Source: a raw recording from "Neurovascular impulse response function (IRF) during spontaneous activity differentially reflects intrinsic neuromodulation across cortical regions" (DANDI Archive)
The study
The authors use widefield imaging of dorsal cortex in awake, head-fixed mice to ask whether the coupling between spontaneous neuronal activity and haemodynamics depends on neuromodulation. Other recordings include an acetylcholine sensor, a mutant control sensor or noradrenergic receptor blockade.

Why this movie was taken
It is one of many resting-state recordings, not chosen for what it shows and possibly uneventful. Female Thy1-jRGECO1a mouse with EEG electrodes and windows over both hemispheres; no stimulus. Three panels show the same field, anterior up (may be rotated or mirrored): left, population neuronal calcium (jRGECO1a); middle, norepinephrine (GRAB-NE); right, total haemoglobin (blood volume). Grey is change from each pixel's clip median, brighter is more: -5.7 to +8.7% dF/F, -3.2 to +3.5% dF/F and -2.0 to +2.0 uM. Black is outside the exposed cortex. 181 frames, 0.3 s apart, 0-54 s; middle and right panels have every second frame interpolated. Single cells are not resolved; fluorescence is haemoglobin-corrected but vessel artefacts can remain; motion and bleaching are uncorrected. No spatial scale. Pupil (recording median 46%) is 61-65% until 20 s, falls to 44% by 30 s, is 51% at 38-40 s and ends at 39%; whisking and body movement are lowest from 46 s.

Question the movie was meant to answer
How do spontaneous calcium, norepinephrine and blood volume vary over the cortex, and how do they relate to each other and to arousal?

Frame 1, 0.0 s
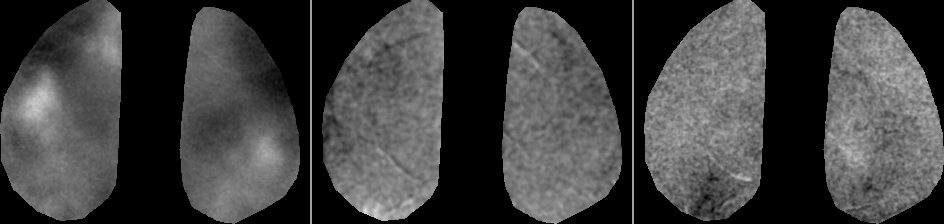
The dorsal cortex of an awake mouse is running on its own, with no stimulus. Thy1-driven jRGECO1a reports pooled calcium, and so spiking and depolarisation, mainly in excitatory pyramidal cells. GRAB-NE reports extracellular norepinephrine, which locus coeruleus axons release broadly across cortex as arousal rises. Total haemoglobin reports blood volume, set largely by the calibre of pial and penetrating vessels. In other work, local activity dilates arterioles within a second or two, while norepinephrine can constrict them through adrenergic receptors. The recording therefore tests whether blood volume follows local neurons, the brain-wide arousal signal, or a mixture.

The animal is aroused now: its pupil is 61-65%, against a median of 46%. Calcium is patchy rather than global. Neurons are most active in a lateral, mid-anterior patch of one hemisphere, probably somatosensory cortex, with a weaker posterolateral patch in the other, while anterolateral cortex is low on both sides. The patches are not mirror images. Norepinephrine is nearly uniform and close to its clip median, despite the large pupil. Blood volume is also near its median, lower posteriorly, and does not copy the calcium patches, as expected if vessels lag; one frame cannot show that. Thin lines in these two panels are probably residual vessel artefacts.

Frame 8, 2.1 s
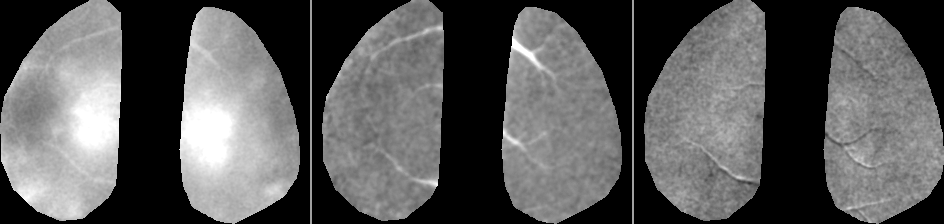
Medial cortex in both hemispheres fires together in a sudden burst. The first patches fade within about 0.6 s and calcium stays fairly even until roughly 1.5 s, when a small medial focus appears in one hemisphere. By 1.8 s medial calcium is rising on both sides, and between 1.8 and 2.1 s it jumps beyond the display range in near-mirror positions. Callosal coupling or shared thalamic input could synchronise the two sides; in other mice spontaneous activity is largely bilateral, most of all near the midline (PMC6510533). The site is probably hindlimb and trunk sensorimotor cortex. Body movement is over twice its recording median at this time, so a movement may be driving it. Vessel edges sharpen in all three panels, which suggests the brain shifted slightly, but edge shifts cannot produce such broad, symmetric patches.

Blood volume has already made one swing, rising evenly in both hemispheres from about 0.35 uM below its median at 0.6 s to 0.45 uM above at 1.2 s, then returning to near it. This precedes the burst and is not medial, so it is not the burst's vascular response; pressure or breathing could cause it. GRAB-NE rises by about 0.9% at 0.6 s, dips at 1.8 s and is near its median now, with no medial peak. Any dilation coupled to this burst should come later.

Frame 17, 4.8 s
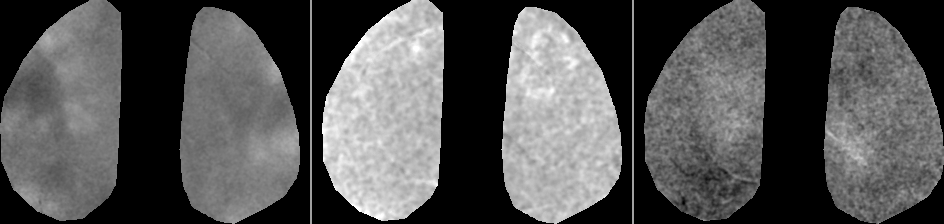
Local vessels dilate after the medial burst, then recover, while norepinephrine rises broadly. Calcium peaks near 2.4 s, when the active zone has spread laterally in both hemispheres, and drops steeply by 3.0 s. Blood volume is by then rising over the same medial territories, peaks around 3.6 s and has mostly faded by 4.8 s, lingering in one hemisphere. The lag of about 1.2 s and matched, bilateral location fit neurovascular coupling: active neurons probably signal arterioles to relax. Branching vessels stand out within the response, probably dilating pial arterioles, although motion also sharpens vessel edges.

GRAB-NE climbs across both hemispheres with the burst, from about 0.4% below its median at 1.8 s to 1.4% above by 3.0 s, and it is still up at 4.8 s, at about 1.9%, while calcium is generally low apart from lateral patches. It lacks the medial focus and stays above its median at 3.6 s although blood volume is high, so added absorption does not explain it. Broad locus coeruleus release as the animal moves is plausible, but the large trunks brighten in both sensors from 2.4 to 4.2 s, so motion contributes. The slight medial dip at 3.6 s overlaps the blood-volume peak and may be residual absorption. The medial vessels fill while GRAB-NE is raised, so norepinephrine, if this is norepinephrine, did not prevent the dilation; it could speed the recovery.

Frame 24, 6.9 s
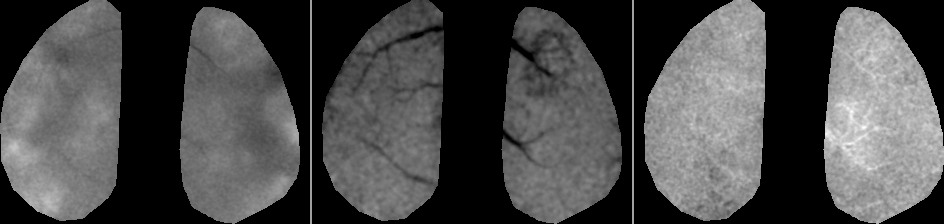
Blood vessels fill across both hemispheres just after a brief lateral calcium burst. Lateral neurons on both sides fire together at 5.4 s, probably in whisker or face somatosensory cortex, perhaps with whisking. By 6.0 s the burst is gone and calcium is low almost everywhere, possibly through inhibition or withdrawn drive; it then recovers, with posterolateral patches at 6.9 s. Blood volume starts rising by 6.0 s and is high throughout by 6.6 s, but it does not copy the lateral burst. It is strongest medially in one hemisphere, where branching pial vessels stand out. A brain-wide dilating influence, or delayed responses to earlier activity, fits better than local coupling alone.

GRAB-NE falls across the cortex in steps from 4.8 to 6.9 s, so the earlier high was not flicker. Falling norepinephrine could relieve constriction. However, its steepest fall mirrors the blood-volume rise and large vessels turn dark, so residual haemoglobin absorption or motion may contribute.

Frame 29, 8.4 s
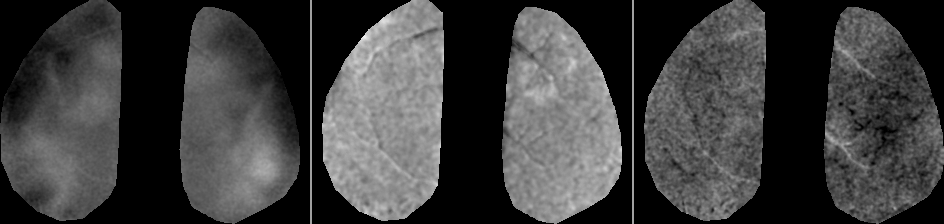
Blood volume collapses across both hemispheres as norepinephrine appears to rise. It stays high until about 7.8 s, then falls to about 0.7 uM below its median by 8.4 s, a drop of about 1 uM in a single 0.6 s sample. In one hemisphere, fine branches in central cortex turn dark, some at or near sites that were bright at 6.9 s, so these are probably arterioles constricting or emptying. The larger trunks running to the midline fill later and remain bright, as expected of veins that empty passively after arterioles. In other work, optogenetically driven arterioles begin to constrict within about 0.3 s but need several seconds to reach their full constriction (PMC9481242), so a pressure change or movement may add to so large and fast a fall.

GRAB-NE bottoms near 7.2 s and climbs everywhere by 8.4 s. Broad locus coeruleus release driving adrenergic constriction is possible, but the two changes nearly coincide, whereas constriction should lag its signal; cause and haemoglobin contamination remain unresolved. Simple absorption would not explain a posterior trunk that is bright in both panels.

Calcium does not predict the collapse's pattern: anterolateral neurons fire in one hemisphere at 7.8-8.1 s, then anterolateral calcium drops on both sides, leaving a posterolateral focus in the other.

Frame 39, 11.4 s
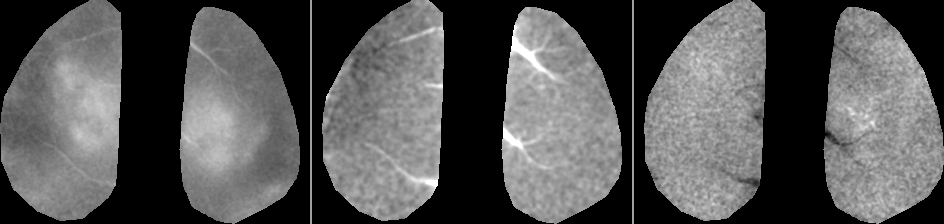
Medial cortex activates again in both hemispheres, probably with a movement, and vessels begin a local response in one. From 9.0 to 10.8 s, neurons fire in brief, shifting lateral and posterior patches. By 11.4 s a broad medial zone is active on both sides, about half as strong as the 2.1 s burst but probably the same sensorimotor network. Body movement between 10 and 12 s is the largest so far, over four times its recording median, which supports hindlimb and trunk cortex as the site. Fine branches, probably arterioles, fill within this zone in one hemisphere. The weaker medial calcium at 10.5 s may have started this, because 0.6 s or less would be quick.

Blood volume is back near its median by 9.0 s, and by 9.6 s it is above it in one hemisphere. GRAB-NE moves the other way in the same samples, highest at 9.0 s and below its median at 9.6 s. The 8.4 s fall thus lasted little more than one sample, too brief to credit firmly to norepinephrine; pressure, motion or residual correction error may explain much of it.

Between 10.8 and 11.4 s midline trunks abruptly lose blood signal while brightening in both sensors. With the animal moving this much, brain movement, perhaps with venous emptying, explains this better than norepinephrine release inside vessels.

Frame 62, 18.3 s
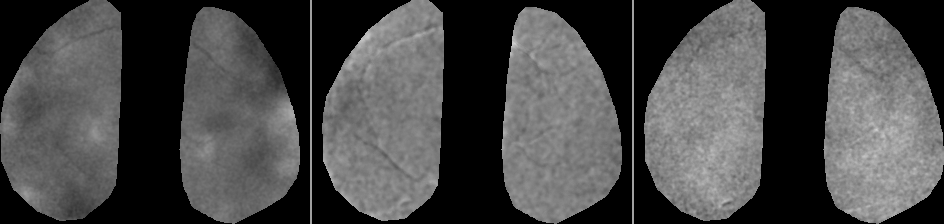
Cortical vessels answer medial activity locally, while broader swings follow lateral bursts only inconsistently. Medial calcium keeps rising to a peak at 12.3 s on both sides, nearly matching the first burst in one hemisphere. In the other, arterioles in the same zone dilate strongly: their branches fill by 12.6 s. Medial blood volume is highest at 13.2 s in both hemispheres, about 0.9 s after the calcium peak, though one shows only a diffuse rise. By 13.8 s it has faded and lateral blood volume is below its median. A weaker medial and central burst at 15.6 s is also followed by medial filling, at 16.8 s.

Lateral or anterolateral neurons fire on both sides at 13.8, 15.3 and 17.1 s, probably in whisker or face cortex. The first precedes broad filling at 15.0 s, when the midline trunk, probably a vein, also fills, and the third precedes a weaker, more posterior filling at 18.0-18.3 s. The second, which is strong, is followed at 15.6 s by abrupt emptying everywhere and only a return to the median. Lateral activity therefore does not reliably bring a brain-wide vascular drive.

GRAB-NE is low at 15.0 s, when blood volume is high, and high at 15.6 and 17.4 s, when it is low. The two change in the same samples and the trunks darken at 15.0 s as they fill, so residual absorption contributes. The pupil stays large, so its size does not explain these swings.

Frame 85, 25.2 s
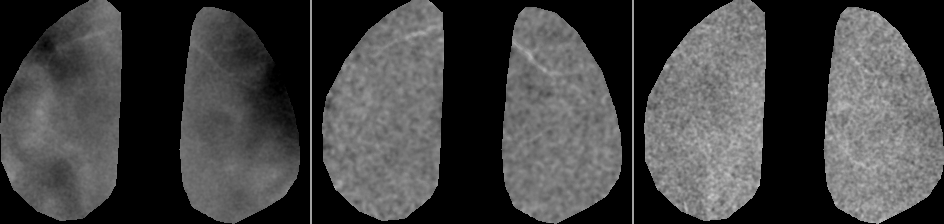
Blood volume now rises and falls across the whole cortex about every 2 s while the animal's arousal begins to fall. It is low at 19.8, 21.6-22.2 and 24.0 s, and higher at 21.0, 22.8 and 24.6 s. Lateral neurons fire on both sides at 21.6-21.9 s, and filling 0.9 s later is strongest laterally in the hemisphere that fired more, so a local response rides on that swing. Anterolateral neurons then burst together on both sides at 23.1 s, yet blood volume falls to its lowest at 24.0 s before refilling, and the filling at 21.0 s follows no comparable burst. Lateral bursts therefore do not drive each swing. Pressure changes from movement may contribute, and breathing sampled only every 0.6 s could appear as a slow rhythm.

GRAB-NE mirrors these swings: high at 19.8 and 22.2 s, very low at 22.8 s, near its median again by 24.0-24.6 s. Its midline-directed trunks change most, and at 24.0 s some are bright here but dark in blood volume. The sensor is not inside blood, so residual haemoglobin absorption or motion probably dominates, weakening the earlier case for norepinephrine-driven constriction. The smaller pupil has no sustained norepinephrine decline yet.

By 25.2 s, anterolateral neurons are quiet, most extensively in one hemisphere.

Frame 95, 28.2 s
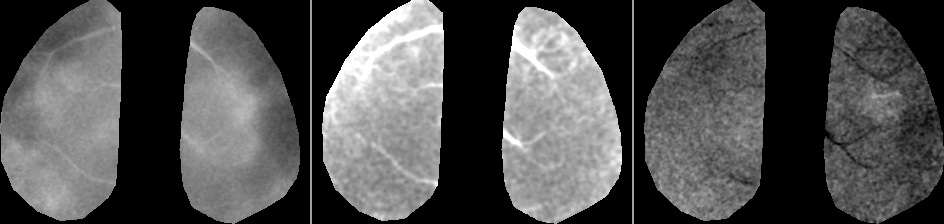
Central cortical vessels dilate locally while blood volume falls around them, separating local coupling from the brain-wide swing. Blood volume first drops everywhere, reaching about 0.8 uM below its median at 26.4 s, and branches in central cortex of one hemisphere darken, probably constricting arterioles. At 26.7 s neurons fire strongly in central cortex there and at a medial focus in the other hemisphere. As blood returns at 27.0-27.6 s branches fill at the central site, and a weaker medial blood-volume patch matches the opposite focus. At 28.2 s the central branch stays bright although surrounding cortex and trunks have emptied, so active neurons probably sustain arteriole relaxation against the wider fall.

GRAB-NE is low at 27.6 s and surges by about 3% in one 0.6 s sample to 28.2 s, most strongly anterolaterally in one hemisphere. Because the pupil shrinks over this period and the trunks brighten as they lose blood, reduced absorption or motion is likelier than arousal-linked norepinephrine release. The brief, dark anterior GRAB-NE focus lies off the dilated site. It sits where the sensor formed a bright ring at 4.8, 9.0 and 22.2 s and a dark one at 7.2 s, and its sign follows the overall signal, so it is a fixed local feature rather than a separate norepinephrine event.

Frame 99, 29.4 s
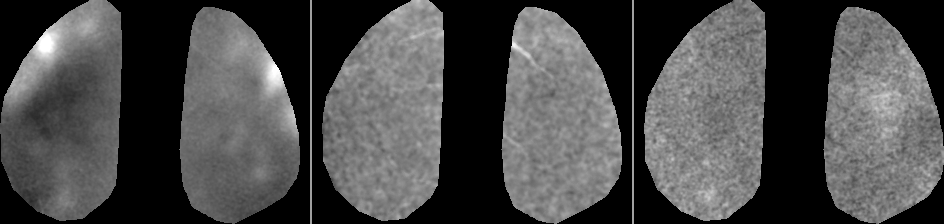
Anterolateral neurons on both sides burst together at 29.4 s, within one 0.3 s step of a quiet, fairly even cortex. Callosal coupling or shared thalamic drive could synchronise them, probably in orofacial or whisker cortex, though the foci are not exact mirrors. In the more strongly active hemisphere, central calcium falls lower still, perhaps through lateral inhibition. Blood volume shows no matching patches yet, as expected if vessels lag.

The earlier central response is ending. Its neurons fire again at 28.5 s and quieten by 29.1 s; the bright branch persists until then and fades at 29.4 s, leaving a diffuse patch. Blood has probably moved from the dilated arteriole into smaller downstream vessels. The surrounding cortex has meanwhile refilled to near its median.

GRAB-NE falls back to near its median by 28.8 s, and the trunks fade in all three panels as blood volume recovers. This strengthens absorption or motion as the main cause of the 28.2 s surge, although a brief norepinephrine release cannot be excluded.

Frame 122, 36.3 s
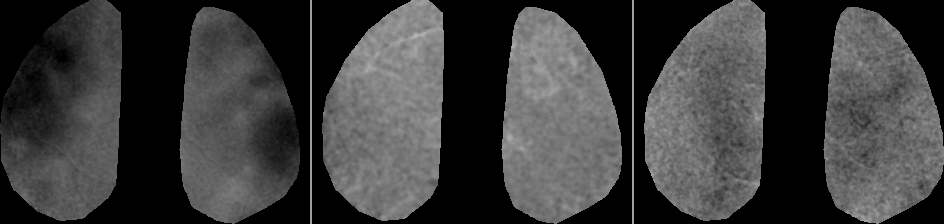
Vessels across both hemispheres fill in the strongest broad swing so far, then empty below their median. The 29.4 s anterolateral burst is over by 29.7 s. Blood volume falls everywhere to about 1 uM below its median at 30.0 s, and when it recovers at 30.6 s the anterolateral sites hold only slightly more blood than the rest, so any local coupling is weak. Scattered patches are active by 31.8 s, and at 32.1-32.4 s lateral neurons fire strongly on both sides, probably in whisker or face cortex, while anterior cortex falls deeply quiet. Blood volume starts to rise by 33.0 s, first over the lateral site in the more persistently active hemisphere, peaks everywhere at 33.6 s at about 1.2 uM, and has faded by 34.2 s. The 1.2-1.5 s delay fits coupling to the lateral burst, but the peak is much more uniform, so a brain-wide influence is added. By 34.8 s blood volume is well below its median and central branches in one hemisphere darken, probably constricting arterioles.

GRAB-NE falls as blood volume rises and is about 1.1% above its median at 34.8 s, when blood is lowest, then returns by 35.4 s. Norepinephrine could constrict vessels, but the mirrored timing and dark vessels implicate residual absorption. An anterior dark focus at 33.9 s is the fixed ring site again.

Lateral neurons fire once more on both sides at 35.4 s, and by 36.3 s lateral calcium is very low on both sides, perhaps because sensory drive has lapsed or inhibition has increased.

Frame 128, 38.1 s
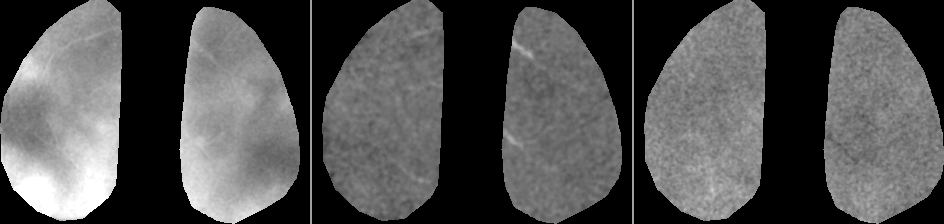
Neurons across both hemispheres activate almost together at 38.1 s, within one 0.3 s step of modest, patchy activity. Calcium exceeds the display range in posterior and posteromedial cortex of one hemisphere, probably visual and retrosplenial areas, and rises less in the other. The lateral zones that were quietest at 36.3 s stay relatively low, so this structured pattern is unlikely to be only a lighting or motion artefact. The pupil re-enlarges around now, so a brief arousal or movement may be recruiting cortex through thalamic or cholinergic input. The preceding anterolateral foci, in one hemisphere at 37.2 s and the other at 37.8 s, were brief and local.

GRAB-NE shows no surge with this activation. It falls by 37.2 s as blood volume refills, and trunks switch from bright to dark and then bright again by 38.1 s, so residual absorption or motion remains likely. Because vessels had recovered before the calcium jump, any dilation it drives should appear later.

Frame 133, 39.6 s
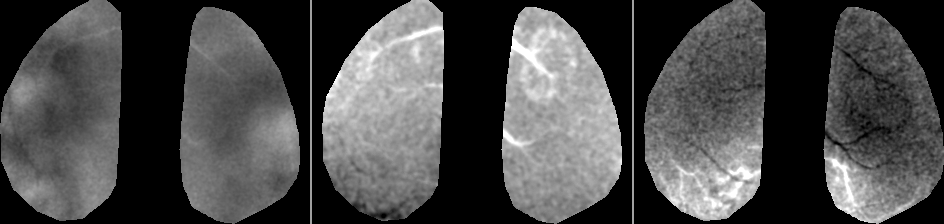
Posterior arterioles dilate after the 38.1 s activation while the rest of the cortex loses blood, the clearest local coupling since the medial responses. Posterior calcium fades through 38.4-39.0 s, leaving brief anterolateral and lateral foci. Pial branches fill posteriorly between 38.4 and 39.0 s and stand out by 39.6 s, so the response is clear within about 0.9 s of the burst. In the opposite hemisphere a posteromedial branch also fills strongly, but the surrounding posterior blood volume is lower and already easing by 39.6 s, in keeping with its smaller calcium rise. Neighbouring trunks stay dark, as expected of veins that have not yet filled.

GRAB-NE climbs steadily outside the posterior zone as blood volume falls. With the pupil re-enlarging, locus coeruleus release could be constricting vessels elsewhere while active neurons override it posteriorly. This is a better case for norepinephrine than the 28.2 s surge, but body movement is near its recording median, and the posterior GRAB-NE dip and bright trunks mirror blood volume, so absorption still contributes. The bright ring in anterior GRAB-NE is at the same site as before and again follows the sign of the surrounding signal, without a blood-volume counterpart.

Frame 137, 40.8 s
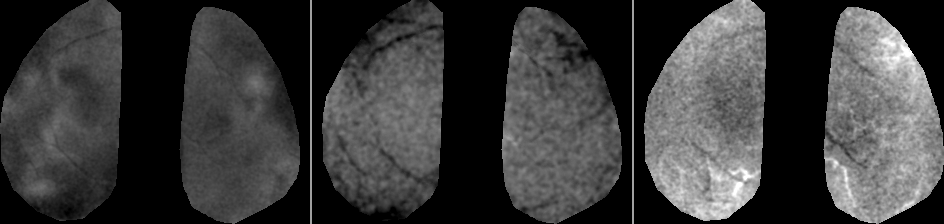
Anterolateral neurons in both hemispheres fire together, and blood then returns across the cortex. Near-mirror calcium foci appear at 39.9 s and spread into anterolateral bands by 40.2 s, probably through orofacial or whisker motor cortex, while lateral cortex just behind them falls very low, perhaps through inhibition. The burst lasts longer in one hemisphere and is gone by 40.8 s, leaving weak patches.

Blood volume rises broadly between 40.2 and 40.8 s, most strongly over the anterolateral site in the hemisphere with the briefer burst. The location and sub-second lag fit early local dilation, but the wider filling suggests an added brain-wide influence. Posterior branches fade unevenly, so that earlier response is ending.

GRAB-NE falls everywhere and its ring-like patches disappear. Norepinephrine withdrawal could relax vessels, but the anterolateral dip overlaps new filling, implicating absorption; anterior trunks dark in both panels are not explained by added blood alone, so motion or correction error probably contributes.

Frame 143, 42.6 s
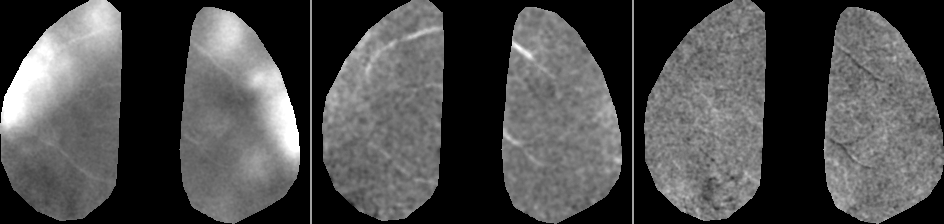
Lateral neurons in both hemispheres start a strong burst that spreads forward within about 0.6 s. A moderate central calcium band fades first, at 41.1-41.7 s; then near-mirror lateral foci appear at 42.0 s, intensify by 42.3 s, and occupy most of the anterolateral margin by 42.6 s. Whisker or face sensory cortex is probably recruiting orofacial and whisker motor areas. Whisking and body movement from 42 to 44 s are at the lowest values so far, so spontaneous thalamocortical activity is likelier than a movement. Anterior cortex beside the foci dips at 42.3 s before partly activating, possibly through brief inhibition.

Vessels are still answering the previous anterolateral burst: anterolateral blood volume peaks on both sides at 41.4 s, about 1.2-1.5 s after it, higher in one hemisphere. Central branches in that hemisphere, probably arterioles, fill at 41.4-42.0 s and empty by 42.6 s, along with the posterior branches. By 42.6 s blood volume is near its median without yet following the new burst.

GRAB-NE is lowest at 42.0 s, although blood volume has begun easing, so simple absorption does not explain that trough. Its rebound accompanies the burst and could be norepinephrine release, but the trunks brighten most, so absorption or motion still contributes. The anterior ring reappears dark as the whole signal falls, as expected of a fixed feature.

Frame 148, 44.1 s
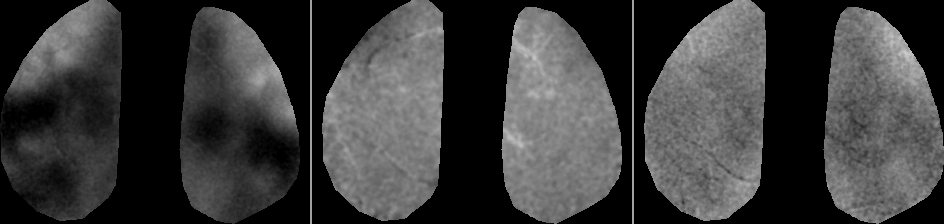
Lateral neurons stop firing almost at once and fall into a deep quiet phase, while vessels at the burst site fill. Between 42.6 and 42.9 s, lateral calcium drops from beyond the display range to below its median on both sides, leaving brief anterior foci, and it is lowest near 43.5 s. Synchronised inhibition or lost thalamic drive could end the burst this way. Central and medial neurons activate moderately at 43.2-43.5 s, then quieten; by 44.1 s low calcium spans much of central and lateral cortex, with anterolateral activity returning. The animal is scarcely moving or whisking, and such alternation resembles quiet-wake slow waves, though the EEG is not shown. In other work the two barrel cortices are coupled through the callosum in quiet wakefulness but not during whisking (PMC8253780), which would suit the symmetry.

Anterolateral blood volume rises to about 0.4 uM on both sides by 43.8 s, 1.2 s after the burst, whereas central and medial blood volume there is below its median from 43.2 s. As after the 39.9 s burst, this filling is local; unlike then, the rest of the cortex does not fill with it.

GRAB-NE shows only a slight, even rise by 44.1 s. The bright trunks mostly fade by 43.5 s without a sustained surge, weakening norepinephrine release as the explanation for the 42.6 s rebound.

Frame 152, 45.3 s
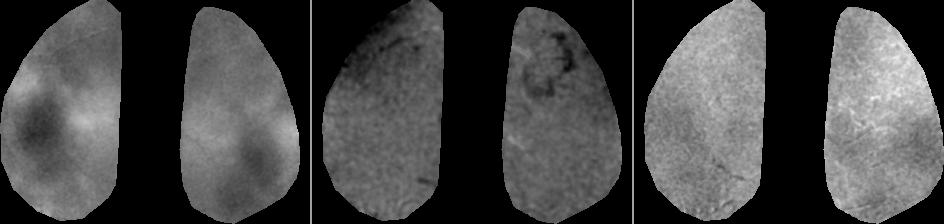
Central and medial neurons leave the quiet phase first, while lateral cortex stays suppressed and underfilled. Calcium recovers centrally on both sides by 44.4 s. The low lateral zones shrink to near-mirror islands by 45.0 s, probably in whisker or barrel cortex, and a central focus then fires in one hemisphere at 45.3 s. Prolonged inhibition or weak thalamic drive could hold these islands down.

Blood volume is low across most of cortex at 44.4 s, then rises from the anterolateral burst site. By 45.3 s central branches, probably arterioles, fill in the hemisphere opposite the new focus, about 0.9 s after its central calcium recovered. Blood volume stays lower over the quiet lateral zones, clearest in that hemisphere, so coupling seems to work in both directions.

GRAB-NE peaks at 44.4 s and falls everywhere by 45.0 s. Absorption fits the anterior dip and fading trunks, but the lateral fall where blood remains low hints at some norepinephrine withdrawal. The ring-like patches still lack a blood-volume match.

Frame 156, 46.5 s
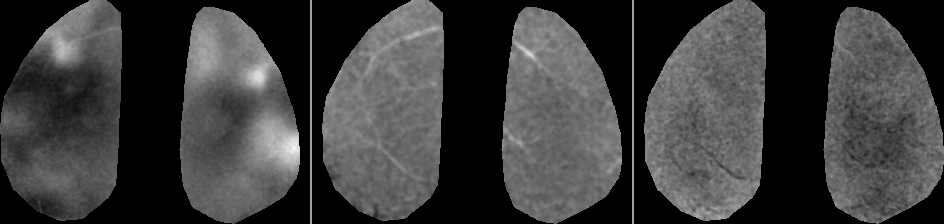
Lateral neurons escape suppression in a brief bilateral burst while vessels constrict or empty across the cortex. Calcium first evens out and falls anteriorly by 45.9 s; at 46.2 s lateral zones fire on both sides, at or beside the former quiet islands, with anterolateral margins very low. By 46.5 s one side has collapsed into broad central and lateral quiet, while the other keeps firing. Near-mirror anterolateral foci are now active. Whisking and body movement are at their lowest from 46 s, as they were at 42-44 s, so the burst need not be movement-driven; rebound from inhibition or spontaneous thalamocortical activity is plausible.

The central arteriolar branches peak at 45.6 s and fade by 46.2 s, leaving blood volume lowest centrally and laterally in that hemisphere. This may be a delayed response to the 43.5-44.1 s quiet phase, within a brain-wide fall. The new burst has no visible filling yet.

GRAB-NE recovers only partly, from about 1% to 0.5% below its median by 46.2 s, and the dark ring-like patches fade with it. Vessels therefore empty while the sensor is still below its median, which argues against norepinephrine as the cause of this constriction; reduced absorption can explain the partial recovery, and one anterior trunk bright in both panels suggests motion.

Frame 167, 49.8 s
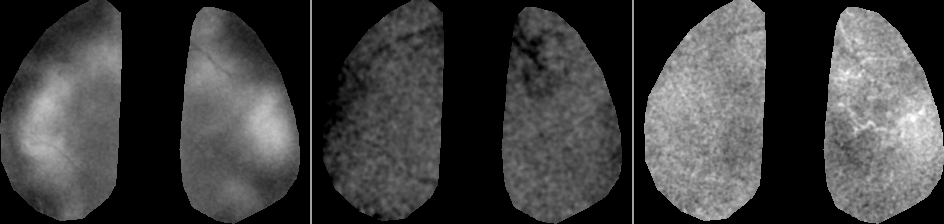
Lateral neurons alternate between bursts and silences, first on one side at a time and then on both together, and vessels reopen. By 47.1 s the previously firing lateral zone has collapsed into deep quiet while lateral patches activate opposite; by 47.7 s that opposite side is quiet. Lateral neurons then fire strongly in one hemisphere at 48.0 s, fall silent at 48.3 s, and fire on both sides at 48.6, 49.2 and 49.8 s, with dips between; the last two bursts spread into broad, near-mirror zones. With movement at its lowest, recurrent thalamocortical activity is likelier than whisking.

Lateral blood volume in the more active hemisphere rises by 47.4 s, probably answering the 46.2-46.5 s burst. Central cortex there stays low, at about 0.7-1.1 uM below its median until 48.6 s, then its branches fill by 49.8 s beside the lateral response, so these arterioles probably switch from constriction to dilation within a wider refilling.

GRAB-NE drops everywhere, from about 0.4% above its median at 47.4 s to 1.1% below at 48.0 s, and stays low. Central blood is still low then, so absorption alone does not explain the fall; norepinephrine withdrawal during low arousal is plausible. The later anteromedial dip overlaps filling trunks, however, and a step completed in one 0.6 s sample leaves motion or correction error possible.

